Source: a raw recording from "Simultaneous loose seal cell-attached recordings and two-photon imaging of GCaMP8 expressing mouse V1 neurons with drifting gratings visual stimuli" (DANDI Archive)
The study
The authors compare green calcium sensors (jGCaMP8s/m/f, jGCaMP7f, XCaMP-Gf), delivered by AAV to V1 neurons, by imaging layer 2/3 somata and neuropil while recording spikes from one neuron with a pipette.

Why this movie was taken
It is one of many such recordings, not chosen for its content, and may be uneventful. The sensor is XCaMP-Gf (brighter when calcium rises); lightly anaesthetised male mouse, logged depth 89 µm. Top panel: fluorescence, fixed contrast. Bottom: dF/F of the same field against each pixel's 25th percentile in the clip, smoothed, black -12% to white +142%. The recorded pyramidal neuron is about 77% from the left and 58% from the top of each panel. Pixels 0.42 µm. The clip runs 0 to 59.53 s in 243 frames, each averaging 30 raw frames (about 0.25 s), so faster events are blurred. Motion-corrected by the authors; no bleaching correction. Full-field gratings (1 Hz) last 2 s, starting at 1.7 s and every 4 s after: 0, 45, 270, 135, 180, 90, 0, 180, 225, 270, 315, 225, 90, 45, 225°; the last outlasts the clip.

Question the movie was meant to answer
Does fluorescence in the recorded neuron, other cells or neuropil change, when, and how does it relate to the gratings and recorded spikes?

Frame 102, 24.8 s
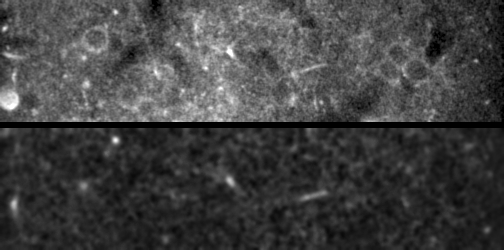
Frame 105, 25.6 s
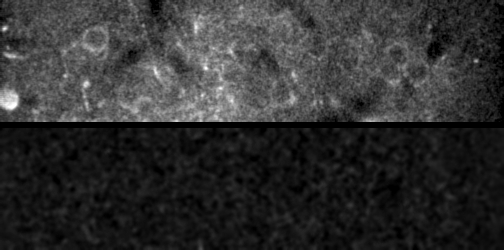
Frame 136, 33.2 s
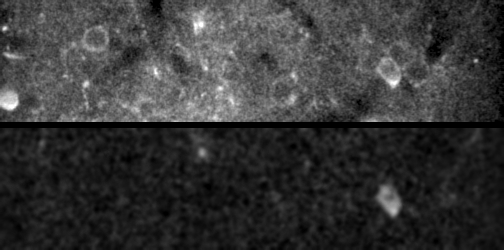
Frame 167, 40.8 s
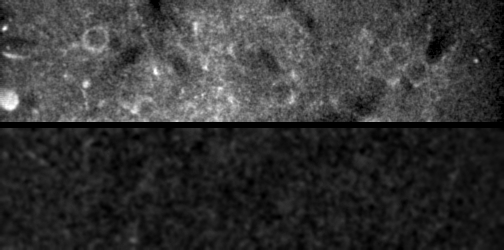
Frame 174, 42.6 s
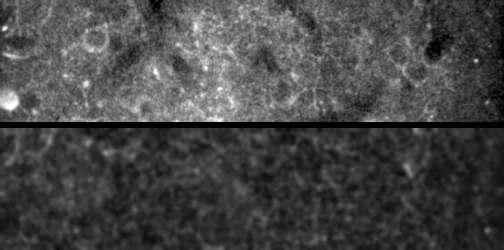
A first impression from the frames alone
A forked neurite and a distant spot light together in both 90° gratings. At 50.9 s, 1.2 s into the second 90° grating, a Y-shaped neurite and a compact spot light strongly while the adjacent ring-shaped soma shows no rise. The notes record the same two places at 22.9 s, also 1.2 s into the first 90° grating. The matched latency of about one drift cycle is notable. Inference: a direction-tuned dendrite with local, non-somatic calcium, and a tuned bouton, or parts of one out-of-plane cell. Only two presentations exist, so chance remains possible.

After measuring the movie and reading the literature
Forked fibre and distant spot flash together
In mouse visual cortex, a forked nerve fibre and a spot 28 micrometres away brightened together in four bursts, three of them during the two showings of one moving pattern; they may be two slices of one cell lying mostly out of view, but the link was not traced and two showings cannot prove a preference.

What would decide this, tracing the link in a z-stack and averaging the session's other 90° trials, could not be done here.

The event itself is real. A forked neurite beside the upper-left ring-shaped soma and a spot 28 µm away brighten at 22.88 s and 50.92 s, each about 1.2 s into a 90° grating, at 11 to 21 times the noise. The fluorescence panel shows it too. Shifts at those frames are at most 0.05 px. Pixel baselines, smoothing and the authors' motion correction are thus unlikely to have created it. Averaging 30 raw frames does limit it: "together" means within 0.25 s, so order or short lags are invisible. The single plane hides depth, so touching in projection is not contact, and the minute-long excerpt holds only two 90° gratings.

Four bursts are shared: 4 of 5 for the fork and 4 of 6 for the spot. Three lie in 90° gratings, two of those in one trial; the fourth follows the end of a 225° grating. The second 90° response has several peaks and the first essentially one, so "matched latency" holds for one burst only.

One neuron cut twice by the plane is the likeliest account, about 70%. Burst amplitudes track each other (r 0.94 over ten frames), and the fork is the only other cluster in the spot's map. Against it, once both 90° trials, the soma event and the 47.97 s burst are removed, r is 0.12, no better than chance. Two similarly tuned cells therefore remain a serious rival at 25%.

The ring soma is probably not the parent. In its one large event its own dendrite lit and the outer arms of the fork did not. A dark ring soma therefore says nothing about local dendritic calcium in the fork; the true parent is unseen.

Direction tuning is untested beyond 2 of 2 gratings at 90° against 0 of 13 others. The spot has the widest gap between responding and other trials of 20 comparable sites, yet across the field same-direction pairs are at chance, 3 of 37.

Separated pairs also light together in 2 of 2 other movies, in pairs picked for high correlation: a neurite and spot in one, two spots in the other. In one of the three pairs measured there, three of four joint frames have an abnormal whole image, so axial movement is not excluded for it.

Passages read of the source paper treat somata and neuropil correction. Branches of one V1 neuron co-varying is known (PMC6974354), and grouping segments by correlation is established (PMC12121936). This is an ordinary instance.

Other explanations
1. Two cells with similar tuning or shared input, about 25%. For: three of four joint bursts share a stimulus; no residual correlation outside the bursts (r 0.12); unshared spot events; no visible link. Against: the 47.97 s burst, matched amplitudes, and no third site as correlated (next best site 0.25).
2. Branch of the ring soma with local calcium, about 4%. For: it touches the soma in projection. Against: the soma's own event, one large event only, lights a different arbor.
3. Motion or field-wide brightness change, about 1%. Against: a check. The mildly low similarity at frame 208 (z -2.0) was not explained.
4. Same cell as the recorded neuron, about 1%. Whole-clip r 0.03, though 0.24 within the second 90° trial, when that neuron also fired; many of its bursts lack fork and spot, and no spikes are listed near 22.9 s.
5. Chance alignment with 90° (separate question from identity), about 50%. For: of 37 sites with two responsive trials, 3 shared a direction against 2.8 expected; 2 sites were active in both 90° trials, mean 1.3 and maximum 10 for different-direction pairs; one joint burst was outside 90°. Against: spot trial peaks of 28.4, 19.2, then 3.9, the widest gap between second and third trial of 20 sites with exactly two responding trials; for both 90° trials to rank highest has probability 1/105 before selection.

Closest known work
Nearest opened: PMC6974354 (passages). V1 layer 5 apical branches of one neuron in one plane co-vary (mean r 0.92; 70 branches, 14 neurons), with under 3% branch-specific events, in darkness and gratings. Same: separated V1 neurites lighting together. Differs: sparse labelling, awake, identity from z-stacks, GCaMP6; here dense labelling, light anaesthesia, inferred identity, lower r. PMC12121936 (opened, passages): separated ROIs grouped as one neuron by correlation because branches leave and re-enter the plane; CA3 axons in behaving animals. PMC6879601 (opened, passages): layer 2/3 somatic tuning survives dendrite removal; related to tuning only. PMC10060165 (opened): source. PMC6664352 and PMC5519560: abstracts only. Left as new: only an instance with XCaMP-Gf in this dataset; no new biology.

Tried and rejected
Motion, field-wide brightness, repeated frames. Ring soma and recorded neuron as parent. Field-wide tuning scan: same-direction pairs 3 of 37, 3 of 38 and 2 of 32 sites in three movies, chance 0.076, 0.095, 0.095. Drift locking: 1 of 2 trials. Correlation outside the 90° trials: came out weak, against the one-cell reading. The automatic site-pair scan did not list fork with spot among its 12 best pairs; it tests single pixels and omits both peaks. My first report said a neurite and spot paired in 2 of 2 other movies; that was wrong, since one movie has two spots (corrected). A field-wide pattern in rec_15971985 (seed 10,467) was not counted.

